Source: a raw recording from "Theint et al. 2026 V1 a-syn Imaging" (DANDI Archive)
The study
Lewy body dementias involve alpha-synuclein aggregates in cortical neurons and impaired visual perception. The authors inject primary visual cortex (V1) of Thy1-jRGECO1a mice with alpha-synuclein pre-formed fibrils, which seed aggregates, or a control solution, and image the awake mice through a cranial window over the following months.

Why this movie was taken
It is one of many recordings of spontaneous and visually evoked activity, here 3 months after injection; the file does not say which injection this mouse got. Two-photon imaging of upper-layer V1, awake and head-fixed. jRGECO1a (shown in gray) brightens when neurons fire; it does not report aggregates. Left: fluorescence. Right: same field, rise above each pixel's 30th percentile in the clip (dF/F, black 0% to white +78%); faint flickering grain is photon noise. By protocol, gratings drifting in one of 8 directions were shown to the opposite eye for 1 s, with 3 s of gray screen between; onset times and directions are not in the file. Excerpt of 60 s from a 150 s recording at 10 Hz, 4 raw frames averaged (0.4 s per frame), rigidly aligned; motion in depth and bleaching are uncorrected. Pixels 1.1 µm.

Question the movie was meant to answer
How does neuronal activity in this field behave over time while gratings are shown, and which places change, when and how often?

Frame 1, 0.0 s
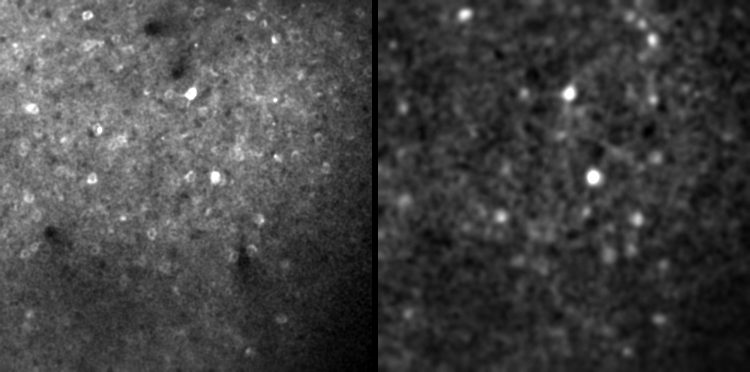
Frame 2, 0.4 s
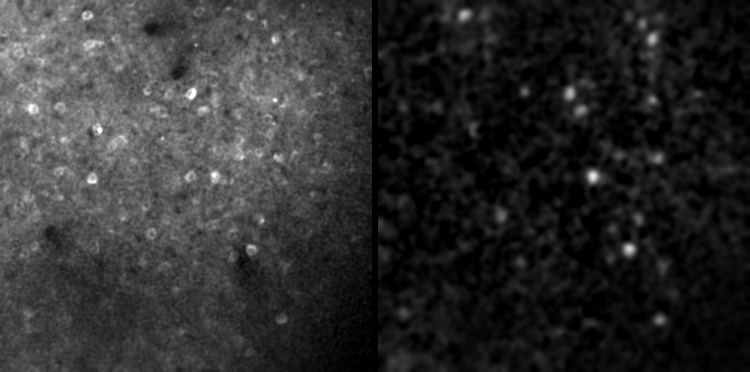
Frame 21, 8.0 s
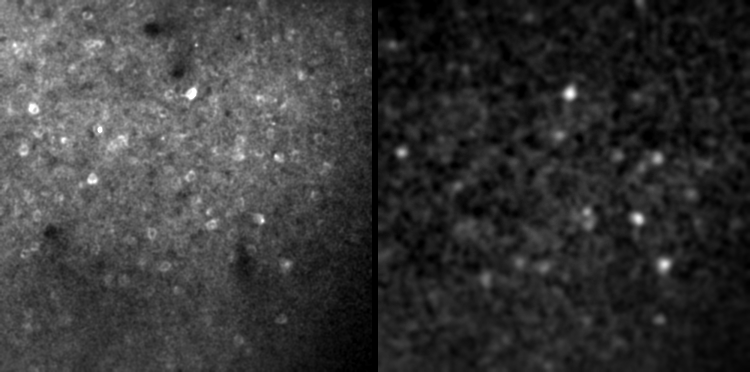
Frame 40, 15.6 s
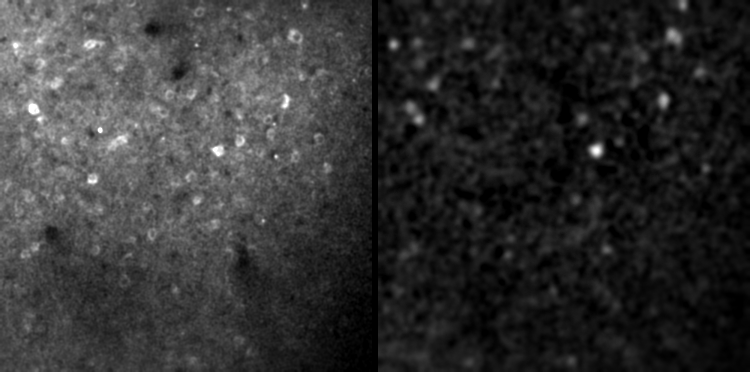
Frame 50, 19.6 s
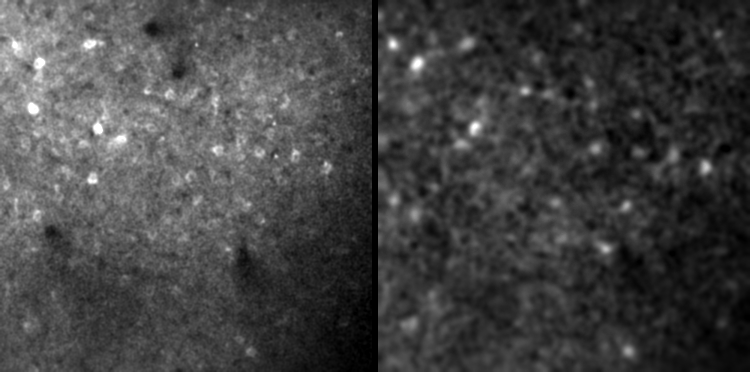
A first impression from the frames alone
Ensemble lags may fit a fixed 32 s sequence after all, with two slots recruiting overlapping cells. Eight directions at 4 s each would repeat every 32 s. The notes pair 0/32 and 4/36 s (lag 32 s), but also 8/52 and 20/40 s, and the summary took the unequal lags as evidence against a fixed order. Comparing close-ups, two right-of-centre cells active at 8.4 s are also active at 40.4 s (lag 32 s) and again at 52.4 s. A cell just left of the upper central neuron is active at 8.4, 20.4 and 40.0 s, and the nearer right-of-centre cell, as far as its position can be read, at 8.4, 20.4, 40.4 and 52.4 s. Modulo 32 s this reduces to two slots, 8/40 and 20/52, sharing cells. Inference: these may be two directions of one orientation or nearby orientations, which would remove the contradiction. Supporting but weak: cycles near 24 and 56 s are both modest, and the rises near 28 and 60 s both fade early.

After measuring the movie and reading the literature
Grating ensembles recur, but not every 32 seconds
In one mouse and one 60 s clip, groups of visual-cortex neurons came back together in later stimulus cycles, but two of them came back in exchanged places, which does not fit the fixed 32-second loop the first reader proposed.

First, what could not be tested: the stimulus log is unavailable, the clip holds 15 cycles, lags of 64 s or more are out of reach, and the two other grating movies had too few responsive cells. Everything about stimulus order is inference from cell patterns in one field of one mouse.

The reader proposed one fixed eight-direction order repeating every 32 s, with the exceptions (8 s like 52 s, 20 s like 40 s) explained by two slots, 8/40 and 20/52, sharing cells.

Activity is locked to a 4 s cycle, and a 4 s signal in the dimmest region occurs in 3 of 3 grating movies and 0 of 3 black-screen movies. The named cells fire when stated, but two of the three also fire in many other cycles.

Across 84 responsive cells, 3 of 7 pairs 32 s apart are alike (0/32, 4/36, 16/48 s) and 4 are not. The two critical pairs fail: 8/40 s -0.11 and 20/52 s 0.05, against 0.53 and 0.37 for 8/52 and 20/40 s. The crossed pairing wins in 2000 of 2000 bootstraps, 16 of 16 analysis settings, 4 of 4 quadrants, and in pixel maps. No simulated fixed-order recording of 2000 gave such a swap, although the simulation lacks shared state noise. The two patterns are not one family: 8/20 s -0.05, 40/52 s 0.08.

Measurements against this reading: the lag-32 s mean is above shuffled order (p=0.018 corrected); 12 of 46 active cells favour the fixed pairing, 29 the crossed one; removing dark and global signals narrows 20/40 against 20/52 s to 0.29 against 0.21; one quadrant has 20/52 s at 0.41; at the earliest response frame the swap is weak, and every compared pair in the two slots shares more cells than chance. The 8/52 s match is the firm half; 20/40 s is weaker.

Seen: recurrent cell patterns with two in exchanged places. Inferred, about 80%: gratings shown in a non-fixed order to orientation- or direction-tuned cells. A partly preserved list fits equally well. Untested: stimulus identity, behavioural state, axial motion, and whether the dark signal is screen light.

Frame averaging, alignment and display scaling act alike on all cycles and cannot readily swap cell patterns; residual lateral motion is below 0.4 px. The nearest paper opened, PMC11015011, already shows recurrent V1 ensembles under randomly ordered gratings in eight directions; nothing biological is left as new. The source preprint could not be opened. Nothing here bears on alpha-synuclein.

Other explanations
1. Fixed 32 s order with two slots sharing cells (the reader's idea): predicts 8/40 and 20/52 s alike; they are not, and crossed pairs win (above). It survives only if behavioural state changed the patterns of exactly these cycles. About 7%.
2. Fixed order with opposite directions confused: needs identical stimuli (8/40 s) to look less alike than different ones (8/52 s), though both patterns match another cycle. Counted in rival 1.
3. Partly preserved order (nearly fixed list, or a shuffle keeping three slots): fits the lag-32 excess and the swap; cannot be separated from full shuffle with 15 cycles. A form of non-fixed order, within the 80%.
4. Cell patterns not identifying stimuli (state, spontaneous ensembles): about 10%; behaviour is not in the file. Inter-stimulus similarity matrix correlates 0.24 with the response matrix, so a minority of the structure is not response-locked.
5. Screen-light leak or neuropil: a 4 s signal exists in the dimmest 3% of the field in grating movies; leak and out-of-focus fluorescence not separated. Regressing it and the global signal out leaves 8/52 s 0.55 against 8/40 s -0.11, but narrows 20/40 against 20/52 s to 0.29 against 0.21.
6. Motion: residual lateral shift at most 0.36 px, no 4 s pattern. Axial motion not measured.

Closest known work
Nearest: PMC11015011 (opened): awake mouse V1 layer 2/3, gratings in 8 directions 'selected randomly', ensembles found without stimulus information and mapped mostly to the 4 orientations. Same: recurrent grating ensembles from population similarity. Differs: stimulus log, GCaMP, 5 min sessions, no alpha-synuclein; most mice saw a blue-only monitor to avoid light contamination. Left as new: nothing biological, only a constraint on this recording's stimulus order.
PMC8376248 (opened): similar population vectors over weeks; single direction, so no order question.
PMC9981605 (opened): random against rotating grating order in mouse V1; known order.
PMC8643497 (opened): alpha-synuclein-seeded mouse cortex, two-photon; passages found show whisking versus stationary correlations, no grating ensembles.
PMC8397766 (not opened; abstract): grating responses stable across sessions.

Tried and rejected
Lag scan by phase: the lag-32 s excess is confined to response phases. Shared active cells: 8/40 s 6 against 2.4 by chance, 20/52 s 12 against 3.5, 8/52 s 9 against 1.6, 20/40 s 16 against 5.1, 8/20 s 9 against 2.7, 40/52 s 9 against 3.0; all exceed chance, so the reader's overlap is real but not diagnostic. Without centring each cell, all pairs are positive (8/40 0.12, 20/52 0.33, 8/52 0.60, 20/40 0.58). One frame before the response peak (phase -0.4 s) the swap is weak: 8/52 s 0.09, 20/52 s 0.18, 20/40 s 0.27. Rank-transformed: 8/52 0.48, 20/40 0.38, 8/40 -0.05, 20/52 0.18. Could the processing make it? Baseline for the dF/F panel, averaging of 4 raw frames and alignment apply equally to all cycles and were not tied to a 4 s cycle; I used the fluorescence panel, not dF/F. A 60 s excerpt of 150 s does limit the lag test to 7 pairs at 32 s and cannot reach 64 s or more. Block boundaries untestable without onsets.

